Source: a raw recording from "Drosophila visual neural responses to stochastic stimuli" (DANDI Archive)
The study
The authors altered ion channel expression in single cell types of the fly motion-detection circuit and imaged optic lobe neurons while living flies viewed visual stimuli, to ask how input timing relates to speed tuning. T4 (light edges) and T5 (dark edges) are direction-selective; T4 receives excitation from Mi1 and Tm3 and inhibition from Mi4 and CT1.

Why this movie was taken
It belongs to the set with RNAi against the calcium channel cacophony in Mi4 (female fly). Two-photon imaging (930 nm) of T4 and T5 expressing GCaMP6f, brighter when calcium rises. Left: fluorescence, fixed contrast. Right: dF/F against each pixel's 25th percentile in this clip, from -39.2% (black) to +583% (white), so no change is dark grey; dim pixels damped. Clip 0 to 59.69 s, 195 frames about 0.31 s apart, each averaging 4 raw frames (raw 1-780 of 12762); timing assumes 13 Hz, though the series header says 3 Hz. Smoothed by 1 px, enlarged 2x; scale and orientation unknown. Frames appear already motion-corrected, so black margins and jumps can occur; bleaching uncorrected. Stimulus content and times are not stored; horizontal stripes or uniform flicker are probably stray stimulus light.

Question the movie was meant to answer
Does the calcium signal of T4 and T5 neurons change during this part of the session, and if so where and when?

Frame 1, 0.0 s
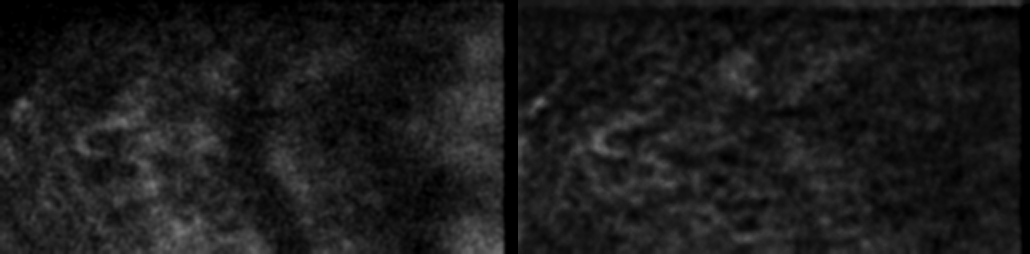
T4 and T5 neurons, the first strongly direction-selective cells of the fly's motion pathway, are the cells carrying GCaMP6f here. From other work, T4 dendrites in medulla layer 10 compare light-edge signals from neighbouring points in space: Mi1 and Tm3 excite them, while Mi4 and CT1 inhibit them; T5 does the equivalent for dark edges in the lobula, without Mi4 [PMC6338461]. Both send axons to four lobula plate layers, one per preferred direction, where calcium entry drives transmitter release. Knocking down cacophony, the presynaptic calcium channel, in Mi4 should weaken Mi4's release and so its inhibition of T4; T5 should be less affected. The recording asks what calcium signals remain.

At this moment the labelled tissue is modestly above its resting calcium on both sides of a darker gap: dF/F averages about 35% in the mottled neuropil and about 25% across the gap, while the bright far region is close to baseline. A hooked profile and a small patch nearby stand out further. The hook could be a bent neurite or cytoplasm around a GCaMP-poor nucleus; one frame cannot show whether it is active. Without scale or orientation, I cannot assign layers or separate T4 from T5.

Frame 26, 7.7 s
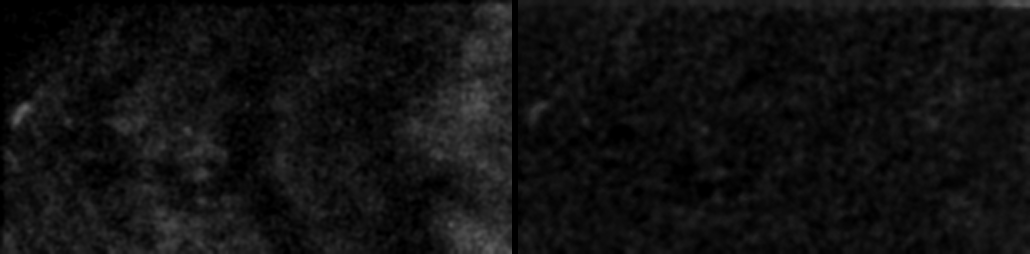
The neuropil around the hook falls back to baseline over the first 2 s, then stays mostly quiet. The hook and mottled neuropil lose their raised dF/F together, with only a remnant of the hook left at 1.2 s, and the tissue across the gap falls from about 25% to zero over the same time. A shared fall across both compartments could be calcium being cleared after activity before the clip, since GCaMP6f can decay this fast. However, the correction margins shift over the same seconds, so the brain was moving, and slight focal drift could also have removed the hook.

At 6.5 s a thin, curved process along the tissue edge brightens along its length, then largely fades within one frame, leaving its persistently bright end. The margin shifts furthest in just that frame, so this is probably a fibre passing through focus, though brief calcium entry is possible. Neither compartment responds with it, so nothing yet points to a visual drive or an effect of the Mi4 knockdown.

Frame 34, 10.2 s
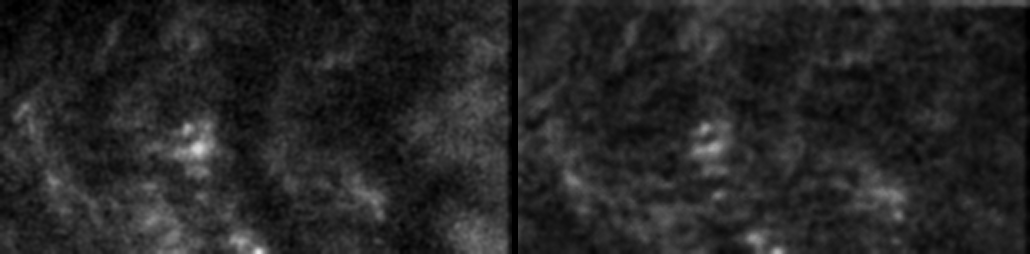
T4 and/or T5 neurites now show the clip's first strong, multi-site calcium rise, and it comes in sequence. After the quietest moment at 8.0 s, one patch of the neuropil brightens modestly by 8.9 s. A second patch, a set of beads nearer the dark gap, joins at 9.2 s and climbs steeply by 9.8 s as the first fades. By then the curved strip along the tissue edge and a patch across the gap have also risen. At 10.2 s these three remain raised and another bright cluster has appeared at the lower border.

An even glow also builds from 8.6 s over the whole field, including the corner outside the labelled tissue and the dark gap. This is probably stray light from a brightening screen rather than calcium; it rises at about the same time in other flies of the dataset, the Tm3 driver control included. It inflates dF/F everywhere but also hints that a light stimulus has begun. Staggered, compact responses on top of it are what a moving bright pattern could produce as it crosses retinotopically arranged cells. The brain shifts slightly around 9.8–10.2 s, so focus may contribute along the edge strip. A role for weakened Mi4 inhibition cannot be judged from this fly alone.

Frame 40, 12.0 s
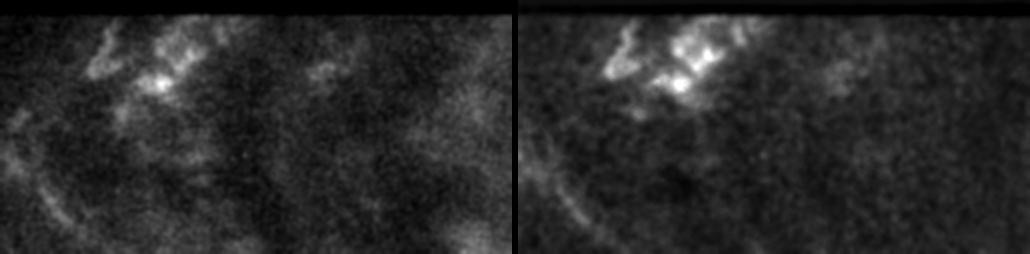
T4 and/or T5 neurites hand activity from one part of the neuropil to another, and the second response is the strongest so far. The beads beside the dark gap, their partner across the gap and the lower cluster hold until 10.5 s, then dim by 11.1 s. At 11.4 s a new cluster switches on at the opposite, upper border, intensifies by 11.7 s along with a neighbouring thin process, and by 12.0 s has extended toward the middle of the neuropil. A weaker patch lights across the gap at the same border and also moves inward between 11.7 and 12.0 s. Two separated compartments thus change together and in the same direction, as retinotopically matched inputs would make them.

The brain moves during the handover: the far bright region fades from 10.8 to 11.4 s, so part of the dimming is probably focal. That region is back by 12.0 s while the first patches are not, suggesting their calcium really fell. The new cluster and process were faintly present at 10.2 s, which favours calcium entry over fresh tissue entering focus. A moving stimulus is now the likelier cause, though its content is not stored.

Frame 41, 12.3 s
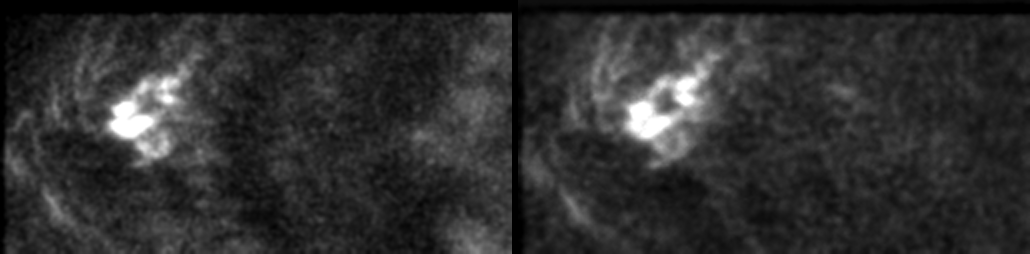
T4 and/or T5 neurites carry the activity further into the neuropil, and the response becomes the strongest so far. A site that was only faintly raised at 12.0 s now exceeds the top of the dF/F range, joined by a second hot spot and thinner links around a dim centre, with a weaker loop beside them. These are probably swollen terminals or branches of neighbouring cells, with the dim centre being unlabelled or inactive tissue. Meanwhile the sites that led at 12.0 s dim sharply and the neighbouring thin process nearly disappears, leaving faint curved fibres. The patch across the gap keeps its peak dF/F but shrinks, and it too has moved farther from the upper border, so the two compartments remain in step although their strengths differ greatly.

This parallel advance fits a stimulus sweeping across retinotopically ordered cells. Losing so much signal within 0.3 s is fast for GCaMP6f, so a focus or tissue shift probably contributes. However, the edge strip and far bright region move little, and the front has travelled much farther than the tissue has shifted, which argues against simple displacement of the whole field.

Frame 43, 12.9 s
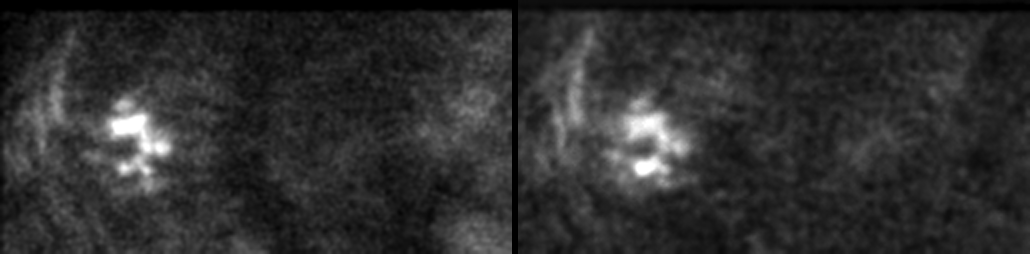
T4 and/or T5 neurites keep calcium high while the active sites move on again; 12.6 s is the peak of the response so far. The main hot cluster broadens, and the weak loop beside it becomes a second intense site with a short, branched extension. The hot spot nearer the upper border falls to a faint haze. By 12.9 s the main cluster and loop site have dimmed, while the branched end becomes the strongest dF/F site, part of a beaded chain around a dim centre. The beads are probably varicosities or terminals of one or a few neighbouring cells.

The front has thus continued, at a nearly steady pace, from the upper border toward the lower one, which strengthens the sweeping-stimulus reading. The edge strip fades as a different curved process sharpens, so changing focus may be exposing different parts of an active arbor. Even so, dF/F this high, with the far region largely steady, favours real calcium elevation. Across the gap the rise is weak and diffuse, but it sits at about the same distance from the upper border as the neuropil's front, so the matched response persists at low strength.

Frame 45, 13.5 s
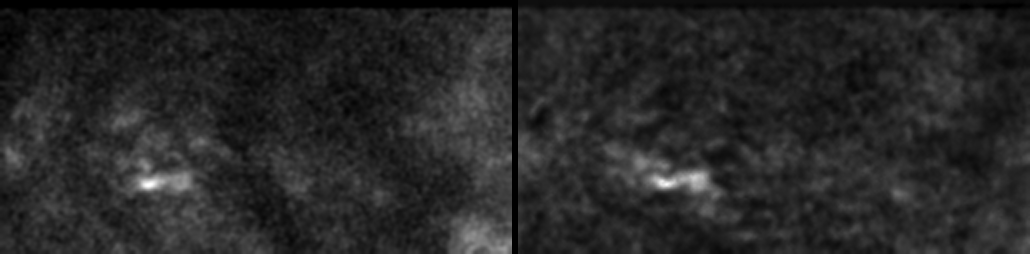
T4 and/or T5 neurites are losing calcium across most of the active cluster, while the response continues along one process running toward the dark gap. By 13.2 s the main hot cluster and its side bead have dropped steeply. The branched end outlasts them, and a thin process beyond it, only faintly raised at 12.9 s, brightens. By 13.5 s the branched end has faded too and this process is the strongest site left, with two swellings that could be varicosities of one neurite or terminals of adjacent cells.

The progression toward the lower border therefore continues for one more step, as successive recruitment of neighbouring cells would produce: the front has crossed well over half of the imaged neuropil in about 2 s. However, the curved edge process disappears over the same frames and the far bright region strengthens, so the brain probably moved in depth, exaggerating the collapse and perhaps sharpening the new process. Calcium clearance and focal loss cannot be separated here. Across the gap only faint patches are raised, but they lie level with the neuropil's front and advance with it, so a weak matched response is still present.

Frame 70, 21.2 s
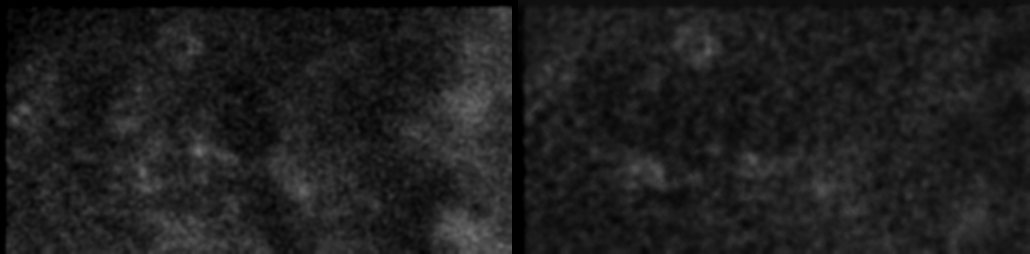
T4 and/or T5 neurites leave the sweep behind and return to a low plateau, with one local calcium rise interrupting it. The process running toward the dark gap has dropped to a thin trace by 14.8 s and is nearly gone by 16.0 s, slow enough for GCaMP6f decay after calcium is cleared. Most of the remaining dF/F, roughly 40% everywhere, is probably stray light from a bright screen, since the corner outside the labelled tissue carries a similar added signal. Two adjacent bead-like sites never quite reach rest: they brighten from 17.8 s, peak at 18.5 s near 350%, and are back to their earlier level by 20.0 s. They occupy the place of the branched end that was hot at 12.9 s, so they are probably terminals of the same cells that reactivated.

In the far region a compact profile near the lower border is raised from about 14 to 21 s, peaking near 19 s; sustained calcium and a structure in focus are both possible. By 21.2 s the cluster is weak, while a ring-shaped profile and patches across the gap stand out modestly. The margin has shifted and the edge fibres are lost, so this is probably partly a new focal plane. Unlike the earlier sequence, the 18.5 s response shows no clear spread.

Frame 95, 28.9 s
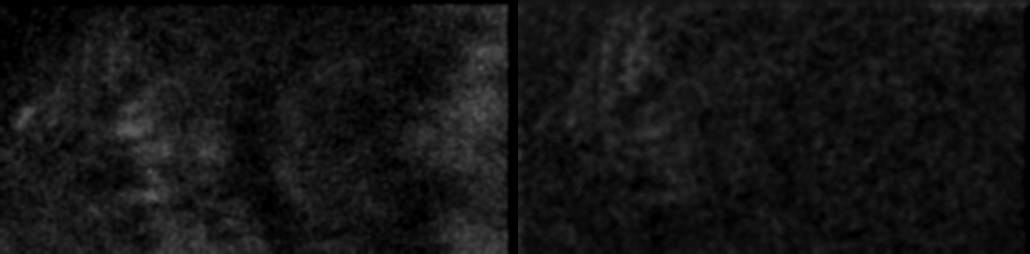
T4 and/or T5 neurites produce a second strong calcium response that sweeps the same way as the first, in both compartments, then return to near baseline. After quiet at 22.5 s, sites near the upper border brighten at 23.4–23.7 s on both sides of the dark gap, along with the previously active beads lower down. At 24.6 s the response peaks: a compact pair of sites in the middle of the neuropil exceeds the dF/F range, in much the same place as the hot cluster of 12.6 s. By 24.9–25.2 s activity has moved toward the lower border, and a strip bordering the gap on its far side is strongly raised at a similar level. Both fade through 26.5 s, and little activity remains at 27.7 or 28.9 s.

The strip remains faintly visible after its dF/F drops, so calcium clearance explains its fading better than loss of focus. The stray glow falls from about 21 s to 27 s, as it does in other flies of the dataset, so the screen is probably darkening. A dark edge crossing the visual field would fit, and in other work T5 responds to such decrements and T4 to increments [PMC5582866]. Any effect of the Mi4 knockdown remains unknown.

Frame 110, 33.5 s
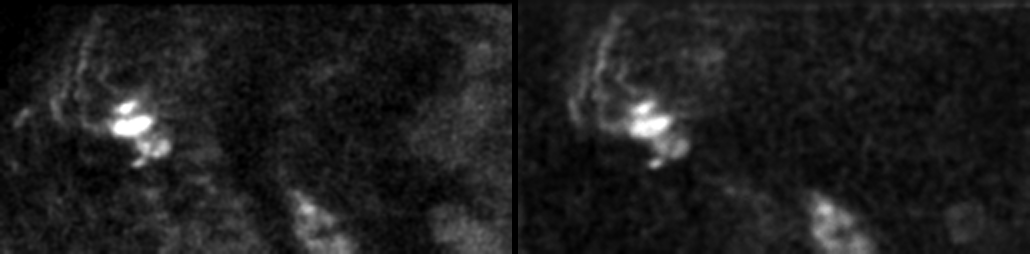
T4 and/or T5 neurites stay near resting calcium for about three seconds, then produce a third strong response, again in both compartments. Residual dF/F is gone by 31.4-32.0 s. From 32.3 s a thin process at the tissue edge brightens, and at 32.6 s the cluster is still only faintly raised. By 33.5 s two adjacent sites in the cluster are intense, with a dimmer looped profile beside them, and a mottled patch is lit across the gap at the lower border. The cluster is close to the hot sites of 12.6 and 24.6 s, so the same cells have probably been driven again.

Curved fibres now appear to run into the hot sites, so these are probably axons or branches feeding swollen terminals, where calcium entry would be greatest. Their position differs from 32.6 s, so a focus change probably contributes. In other flies of the dataset the stray screen glow is rising again over these seconds, so a new light stimulus has probably started. Across the gap the activity now begins at the border where the two earlier sweeps ended. Without stimulus content or matched controls, a Mi4 knockdown effect cannot be established.

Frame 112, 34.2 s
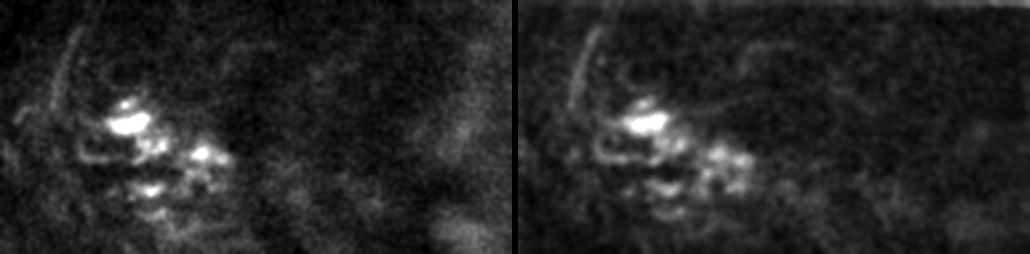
T4 and/or T5 neurites recruit more of the neuropil while the compartment across the gap weakens. By 33.8 s the two hot sites and adjoining loop strengthen, and beaded sites switch on toward the gap and in two bands nearer the lower border. By 34.2 s these newcomers hold or brighten and the main hot site stays intense, but the loop and smaller hot site dim. The beads are probably terminals or varicosities of additional cells.

Across the gap, the patch blurs and weakens at 33.8 s and is faint at 34.2 s, but as it fades its centre moves away from the lower border, so it is probably passing activity along rather than simply switching off. Focus probably contributes, because the margin shifts and the edge fibres change too. The far bright region stays similar and the main hot site persists, so local calcium differences are also likely. The compartments thus share an onset but differ in strength and in which sites lead. Cells with different preferred directions or receptive fields could respond in turn, but this is a guess.

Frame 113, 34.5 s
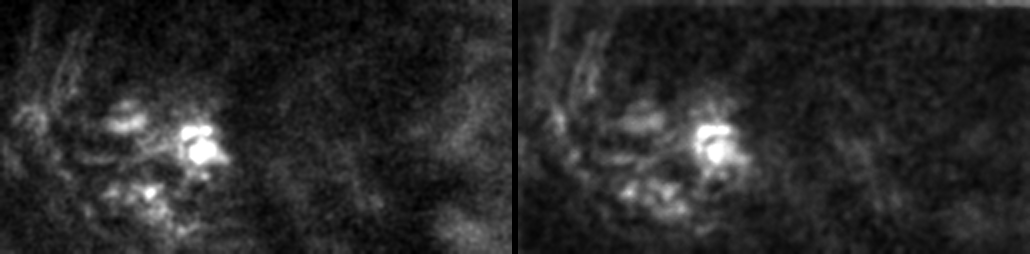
T4 and/or T5 neurites shift their strongest calcium signal from the main hot site to the group of beads nearer the dark gap. Those beads were only moderately raised at 34.2 s; within one frame they become two intense lobes split by a narrow dim cleft, probably adjacent terminals or folds of one swollen arbor. Thin processes now lead toward them across the cluster, perhaps their axons. The former hot site falls to a weak haze, while the bands nearer the lower border stay active with their beads rearranged.

These are the beads that led the first rise at 9.2–10.5 s, yet they stayed nearly silent during the two strong sweeps at 11.4–13.5 and 24–25 s. They may therefore belong to cells, or a layer, with a different preferred direction from the hot cluster, though that is a guess. The rise is plausible for GCaMP6f, but so steep a fall elsewhere in 0.3 s is fast. The edge fibres change from one to several, so a focal shift probably exaggerates the handover. The far bright region stays similar and the compartment across the gap is briefly faint, which favours a local calcium rise over a field-wide artefact.

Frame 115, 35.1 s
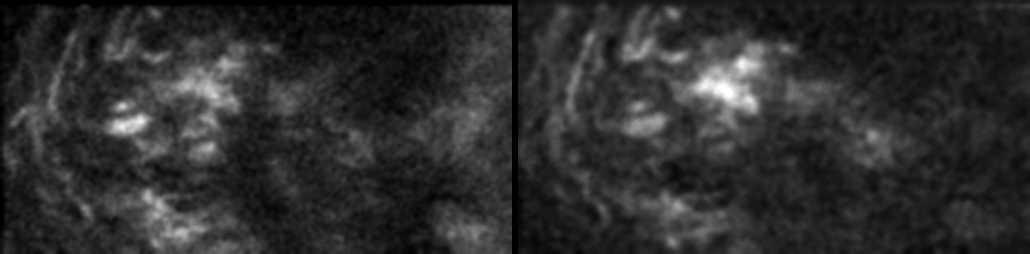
T4 and/or T5 neurites pass the activity on again, along the neuropil's border with the dark gap and toward the upper border. By 34.8 s the two intense lobes have dimmed, while a neighbouring band that was only hazy at 34.5 s brightens strongly, and the two briefly form one continuous arc. By 35.1 s the lobes are faint and the band has broadened into a branched cluster with a new outlying site. Overlapping rise and fall at adjacent sites fits successive recruitment of neighbouring cells, as a moving stimulus would produce, and the direction is opposite to the sweeps at 11.4–13.5 and 24–25 s.

The compartment across the gap strengthens again at 34.8 s and partly fades by 35.1 s. Its patch is now well away from the lower border where it began at 33.5 s, so it has advanced in the same direction as the neuropil's front. Hooked fibres also appear near the tissue edge and the lower bands blur, so focus probably shifts. Still, the far bright region and an oval site in the cluster persist, favouring real local calcium changes.

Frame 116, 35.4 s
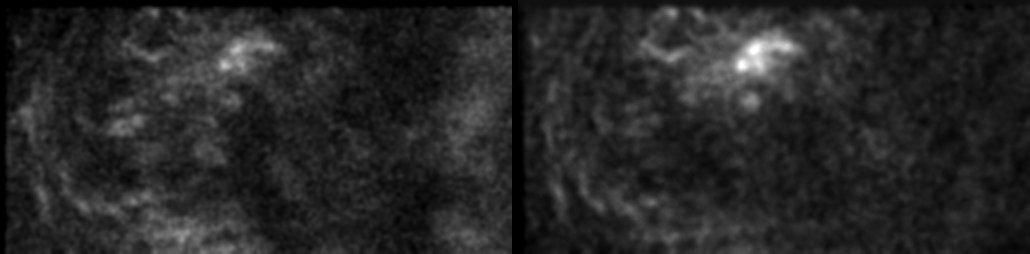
T4 and/or T5 neurites concentrate their activity at the outer end of the branched cluster, close to the upper border. The cluster's main body, the strongest site at 35.1 s, collapses to haze. One outer bead stays intense, its moderately raised neighbour becomes equally strong, and the outlying site brightens and joins them as a curved, branched profile. This is probably a set of neighbouring terminals, or one varicose neurite, filling with calcium as the sites behind it fall. A rounded remnant of the old cluster persists, dimmer, in its original place.

The shared landmarks argue against simple sideways displacement and extend the one-way recruitment, which has now crossed most of the imaged neuropil in about 2 s, as a moving stimulus would make it. The main body's loss within 0.3 s is fast for GCaMP6f, and the edge fibres and lower bands change too, so a focal shift probably exaggerates it. The oval site I used as a stable reference also dims. Across the gap the response is weak, but what remains of it has also reached the upper border, while the far bright region changes little.

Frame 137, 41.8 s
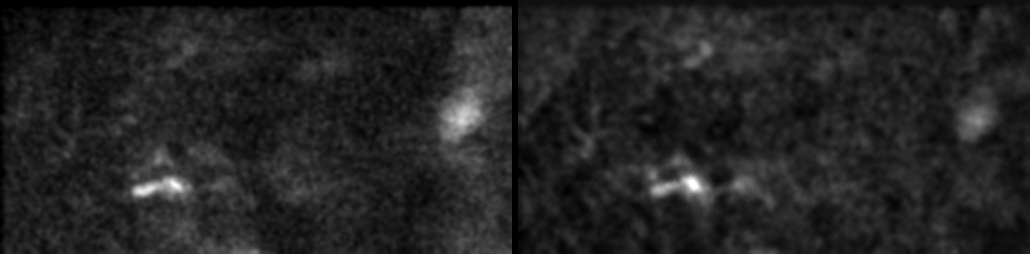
T4 and/or T5 neurites end the third response, pass through several seconds of weak activity, then show a tightly confined bright site. The branched cluster is gone by 36.0 s, while a band at the neuropil's lower border is raised and then fades by 38.8 s. The even glow stays up throughout, so a general dF/F of about 40% here is probably stray light from a bright screen rather than activity. From 39.7 to 40.9 s a thin process stays modestly elevated. An intense two-lobed site appears at 41.5 s and peaks at 41.8 s near where it ran, probably adjoining varicosities or terminals. It closely resembles the process that stood out at 13.5 s, and it appears exactly as the tissue shifts, so refocusing onto a process that was already raised explains it at least as well as new calcium entry. Across the gap there are only weak, diffuse rises.

In the far region a compact profile brightens from about 38 s and reaches more than 200% by 40 s. That could be sustained calcium or a labelled structure entering focus, so this region no longer serves as a stable focus reference.

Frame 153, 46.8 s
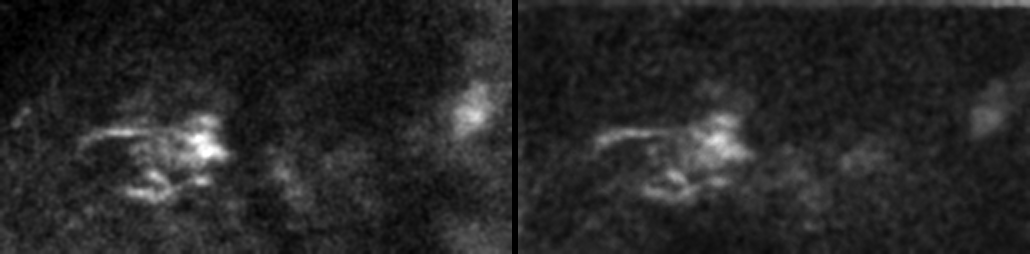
T4 and/or T5 neurites lose the confined bright site, return almost to rest, then launch a fourth strong response in both compartments together. The two-lobed site is lost by 42.5 s as the tissue shifts back, and returns at 43.7–44.0 s during another small shift, so it is probably a raised process moving in and out of focus rather than separate bursts of calcium. The neuropil is quiet at 45.2 s.

At 45.5 s a patch lights across the gap at the lower border, and at 45.8 s a compact site joins it on the near side of the gap. The edge fibres and far region match those at 45.2 s, so this onset is probably real calcium entry. At 46.2–46.5 s a strip across the gap and several neuropil sites are raised together, farther from the lower border. By 46.8 s the first near-side site has faded and a broad cluster with a looped branch is active, joined by a thin process, probably an axon feeding its terminals; the cluster includes the beads beside the gap that were hot at 34.5 s.

The handover fits different cells responding in turn to motion in the same direction as the third response. The edge fibres change too, so focus may contribute.

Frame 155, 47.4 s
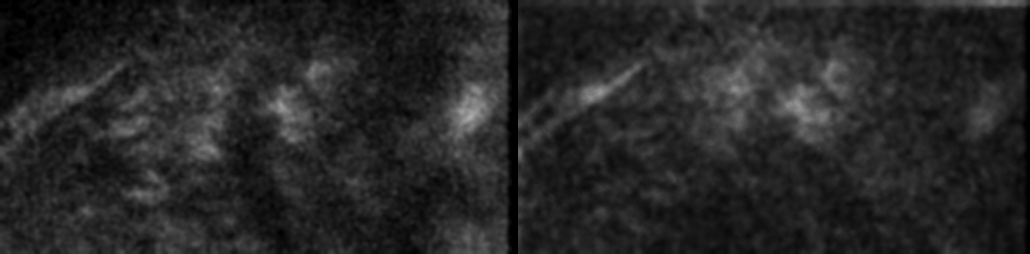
T4 and/or T5 neurites move the fourth response away from the lower border on both sides of the dark gap, and the compartment across the gap becomes the brighter one. At 47.1 s the main cluster shrinks to two fading spots while hazy activity spreads along the neuropil's gap-facing border, and a weak patch is raised across the gap. By 47.4 s the cluster and its thin process have largely lost their dF/F, and a compact site with a smaller neighbour brightens across the gap, farther from the lower border than the strip of 46.5 s. The fronts in the two compartments stay roughly level, so what changes is their relative strength.

Matched progression in two compartments fits a stimulus crossing two retinotopic maps. The stray glow has been falling since about 45 s, here and in other flies of the dataset, so this is probably a dark edge, which would drive T5 [PMC5582866]. The margin shifts and an edge fibre sharpens at 47.4 s, so focus probably contributes. The far bright region and a dim remnant of the looped branch stay in place, however, which favours some real calcium decline over simple displacement.

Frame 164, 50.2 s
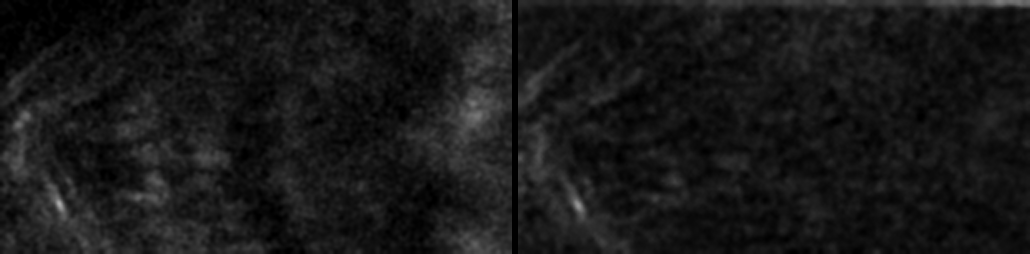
T4 and/or T5 neurites carry the fourth response on to the border opposite where it began, then return almost to rest. At 47.7 s the tissue across the dark gap reaches its highest dF/F of the whole response, as a broad bright patch near the upper border, while the neuropil beside it is already dim. By 48.0 s this patch has weakened and spread outward. At 48.3 s the activity is a row of small bead-like sites at the limit of the imaged tissue, probably terminals of further cells; it is nearly gone by 48.6 s. Since 45.5 s the response has thus crossed most of the field in about 2.8 s, which strengthens the idea of a stimulus sweeping across retinotopically ordered cells, though it may simply have left the field. The stray glow continues to fall over these seconds, as it would if the screen were darkening.

From 49.5 s a short stretch of process at the tissue edge brightens and stays raised at 50.2 s, while the neuropil shows only faint activity. Edge fibres change shape and the far bright region blurs, so this is probably partly a neurite entering focus.

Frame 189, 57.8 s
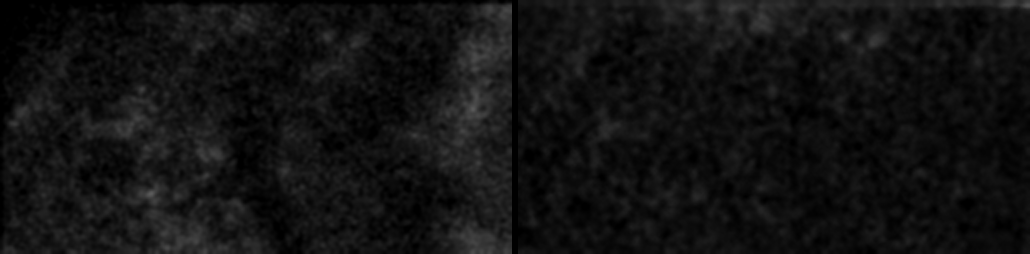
T4 and T5 neurites settle to resting calcium and stay there for most of this interval. The edge process raised at 50.2 s splits into two fainter parallel strands by 51.4 s and is gone from dF/F by 54.2 s. Calcium clearance may contribute, but its changing outline favours fibres leaving focus, as I suspected. From 52.6 to 56.6 s the mottled neuropil on both sides of the dark gap remains visible while dF/F is nearly flat, so the labelled arbors are still in view but largely inactive.

In the far region one compact profile brightens modestly, peaks near 55.4 s and weakens by 56.6 s, either a small calcium rise or a structure drifting through focus.

At 57.8 s weak patches appear near the border where the fourth response ended, including a small pair across the gap. The margin shifts and the far region blurs in this frame, so tissue movement is as likely as a new response. The earlier strong responses began about 9-14 s apart; no fifth is clear yet.

